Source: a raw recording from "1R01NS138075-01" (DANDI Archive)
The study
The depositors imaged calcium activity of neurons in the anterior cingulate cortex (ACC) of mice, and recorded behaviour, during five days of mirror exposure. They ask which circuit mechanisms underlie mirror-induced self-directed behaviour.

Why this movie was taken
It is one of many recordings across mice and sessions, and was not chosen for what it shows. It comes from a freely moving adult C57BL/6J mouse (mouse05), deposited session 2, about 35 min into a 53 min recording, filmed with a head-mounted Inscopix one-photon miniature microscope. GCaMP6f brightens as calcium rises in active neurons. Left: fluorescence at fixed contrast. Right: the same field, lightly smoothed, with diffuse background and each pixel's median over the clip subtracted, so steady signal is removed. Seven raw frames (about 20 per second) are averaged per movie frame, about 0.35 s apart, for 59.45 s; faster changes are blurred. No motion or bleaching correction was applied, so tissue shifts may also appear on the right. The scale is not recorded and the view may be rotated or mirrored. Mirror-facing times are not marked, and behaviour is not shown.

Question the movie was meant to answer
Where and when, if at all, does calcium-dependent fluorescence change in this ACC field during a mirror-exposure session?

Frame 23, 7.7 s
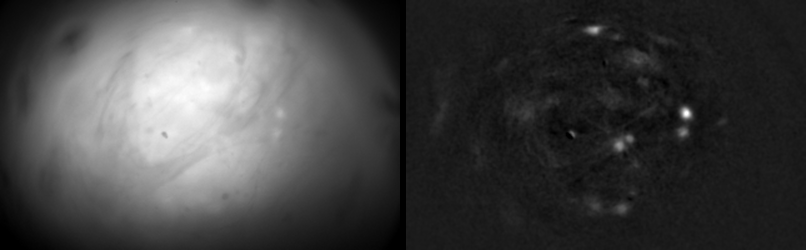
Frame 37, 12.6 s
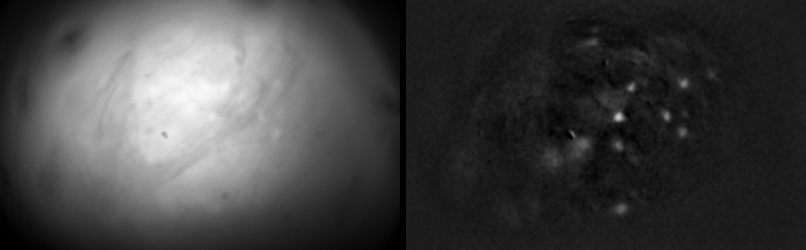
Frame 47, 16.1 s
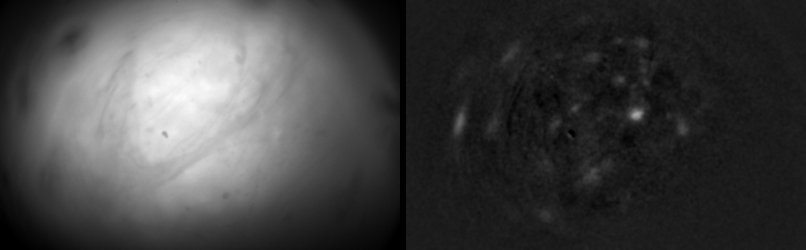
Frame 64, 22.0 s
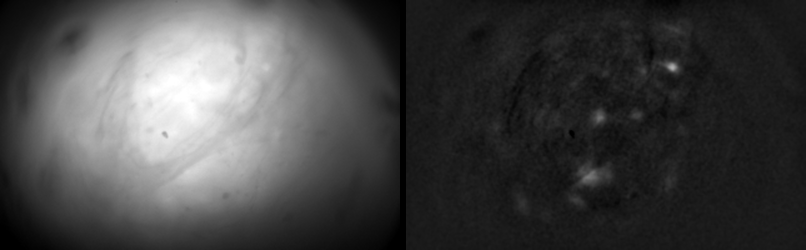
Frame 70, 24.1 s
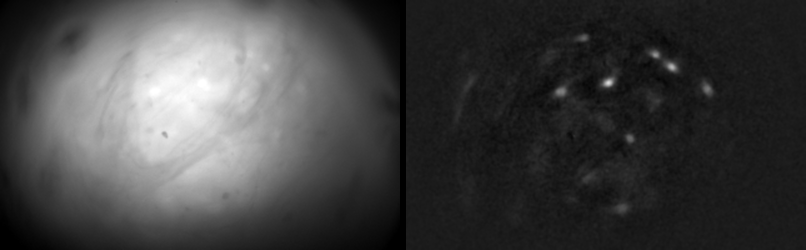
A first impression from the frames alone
The same widely spaced cells appear to be co-recruited in separate epochs. Seen: at 24.1-26.9 s the small central cell, the lower-peripheral cell and an upper-margin cell are raised together. At 45.8-47.6 s sources at the same three positions are raised together again, the small cell only faintly. The small cell and the lower cell also overlap at 6.6-7.7 s. They lie several soma widths apart, so light bleed cannot link them. The notes list recurrence of single cells but not of a combination. Inference: a small assembly may be reactivated, which is how ACC might re-express a state when the animal repeats an action. Alternative: these cells are often active, so chance overlap is likely. The lower cell also fires without the small one (11.9-13.3 s), so coupling is not strict.

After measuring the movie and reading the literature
Three neurons brighten together twice, possibly by chance
Three widely separated neurons in a mouse's frontal cortex did light up together twice in one minute, but among about 126 flickering spots this trio does not stand out from chance, and one minute of film is too short to rule out a loose link between them.

The decisive tests, co-activity over the whole 53-minute recording and alignment to behaviour, could not be run. What follows rests on one minute.

Seen: three neurons far apart in the anterior cingulate field of one mouse brightened together near 25 s and again near 45 s, 3 of 3 cells in 2 of 2 epochs. Each returns to the same place and rises several times above its noise, with less than half a pixel of tissue motion. They lie 71 to 174 px apart, so stray light does not join them. The small and lower cells overlap near 7 s without the upper one, and the lower cell fires without the other two near 12 s, as the first reader said. The small cell was not faint in the second event; it peaked at about 45 s, just before the reader's window. It began first in the first event and together with the upper cell in the second. The lower and upper cells keep no fixed order.

Averaging seven raw frames blurs order below about 0.35 s but cannot create these events. The short excerpt matters more: with two to five slow events per cell, overlap comes easily.

Untested: whether the three form an assembly, and what drives them. The data do not favour it. Among 126 sources, trios sharing at least 12 frames in two or more epochs, the class this trio belongs to, number 62, against 96 +/- 48 when each trace is shifted in time. Recurrent pairs are 973 against 967, and onset-matched trios 1708 against 1543 +/- 160. Of the 325,500 trios, 481 are at least as tight as this one.

Measurements against my reading: taken alone, the trio reaches p of 0.006 to 0.012, although it was picked by eye. Tight trios and long overlaps are in excess (481 against 342; 579 against 403 +/- 54), so some shared drive exists. Recurrent pairs exceed chance in 3 of 6 movies, not this one. And the ranking test is weak: realistic implanted trios looked as ordinary in 63% of 130 trials, while tight implants on quiet backgrounds stood out.

In two other sessions of this mouse the combination did not recur (0 of 2), though one had a brief overlap at p 0.057 and the upper cell was weak in both.

The nearest paper opened describes recurring ensembles in mouse visual cortex, using the same shifted-trace null; others treat prefrontal coactivity and the multiple-testing trap. No source paper was found. Nothing is left as new. I infer a selected coincidence at about 72%, loose shared drive at 18%, a specific assembly at 8% and artefact at 2%.

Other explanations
(a) Shared drive by a repeated action or brain state recruiting a loose population: about 18%. For: the excess joint activity in this clip; recurrent pairs above chance in 3 of 6 movies (other4 1480 against 1309 +/- 28; other3 2743 against 2606 +/- 38; other5 1301 against 1125 +/- 27, though other5 shifted by up to 2.1 px). Against: the other 3, including this movie, are at chance for pairs. No behaviour, so cause untested.
(b) A specific small assembly reactivated: about 8%. For: both of U's 2 events were joined by P and S; S began first or together with U in both; the individual p values above. Against: only 2 events; P has 2 of 4 onsets without U; S starts alone at 22.4 s and fires with P but not U at 7 s; no recurrence in 2 of 2 other sessions. Low test power prevents exclusion.
(c) Optical bleed, motion or processing artefact: about 2%. Against: 71-174 px separations, sub-half-pixel motion, matching locations, GCaMP-like rise and decay. Averaging 7 frames (0.35 s) blurs order but cannot create 1-5 s events. Background and median subtraction depress P beside the plateau neuron (about -3 in a check, -6 to -11 demixed) and so cannot make its rise. Excerpting matters most: one minute yields few events per cell, so slow decays overlap easily.

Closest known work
Nearest: PMC8376248 (opened, passages read): recurring ensembles in mouse visual cortex, spontaneous and evoked, over weeks; pair links tested with 1000 circular shifts. Same: coactive cells and the same null. Differs: two-photon, head-fixed, visual cortex, full sessions; its ensembles exceed shuffles, this trio is not distinguished from them. Left as new: nothing established.
PMC8118626 (opened, passages read): microendoscopic GCaMP in mouse prefrontal cortex; coactivity patterns carry social information beyond single-cell activity, tested with shuffled data. Same: prefrontal, one-photon, surrogates. Differs: labelled behaviour, 10 mice.
PMC6262979 (opened, passages read): compares assembly-detection algorithms for calcium data, which diverge; default simulation 3600 s.
PMC3805944 (opened, passages read): why testing individual coincidence patterns is a severe multiple-testing problem; spike trains, not calcium.
PMC10942583 (not opened, abstract only): ACC miniscope and cerebellum in social behaviour.

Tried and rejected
First batch source extraction gave no output, rerun in two parts. In a check, local peak refinement moved S onto a brighter neighbour near (229,144), and U in session 1 off target; those S and U traces were discarded for fixed, demixed positions. For the record, a check's main-movie S correlations were lower (0.24, 0.17) because of that error. The 1.75 s onset rule counted S-P-U once, because S's first detected onset (21.7 s) lay outside it; a wider window was tested. The first positive control damped the background to 0.3, and so overstated the test's power; with realistic solo events and full background the power is poor, and I lowered my confidence accordingly. An earlier draft stated an S-U-P order in both events; the traces show it only in the second, and that is withdrawn. Surrogates wrap a 60 s clip and assume stationarity. The right panel may clip at 57.7 raw units, which affects the plateau neuron most. Sources are Gaussian footprints on a compressed display movie, not CNMF-E on raw data.

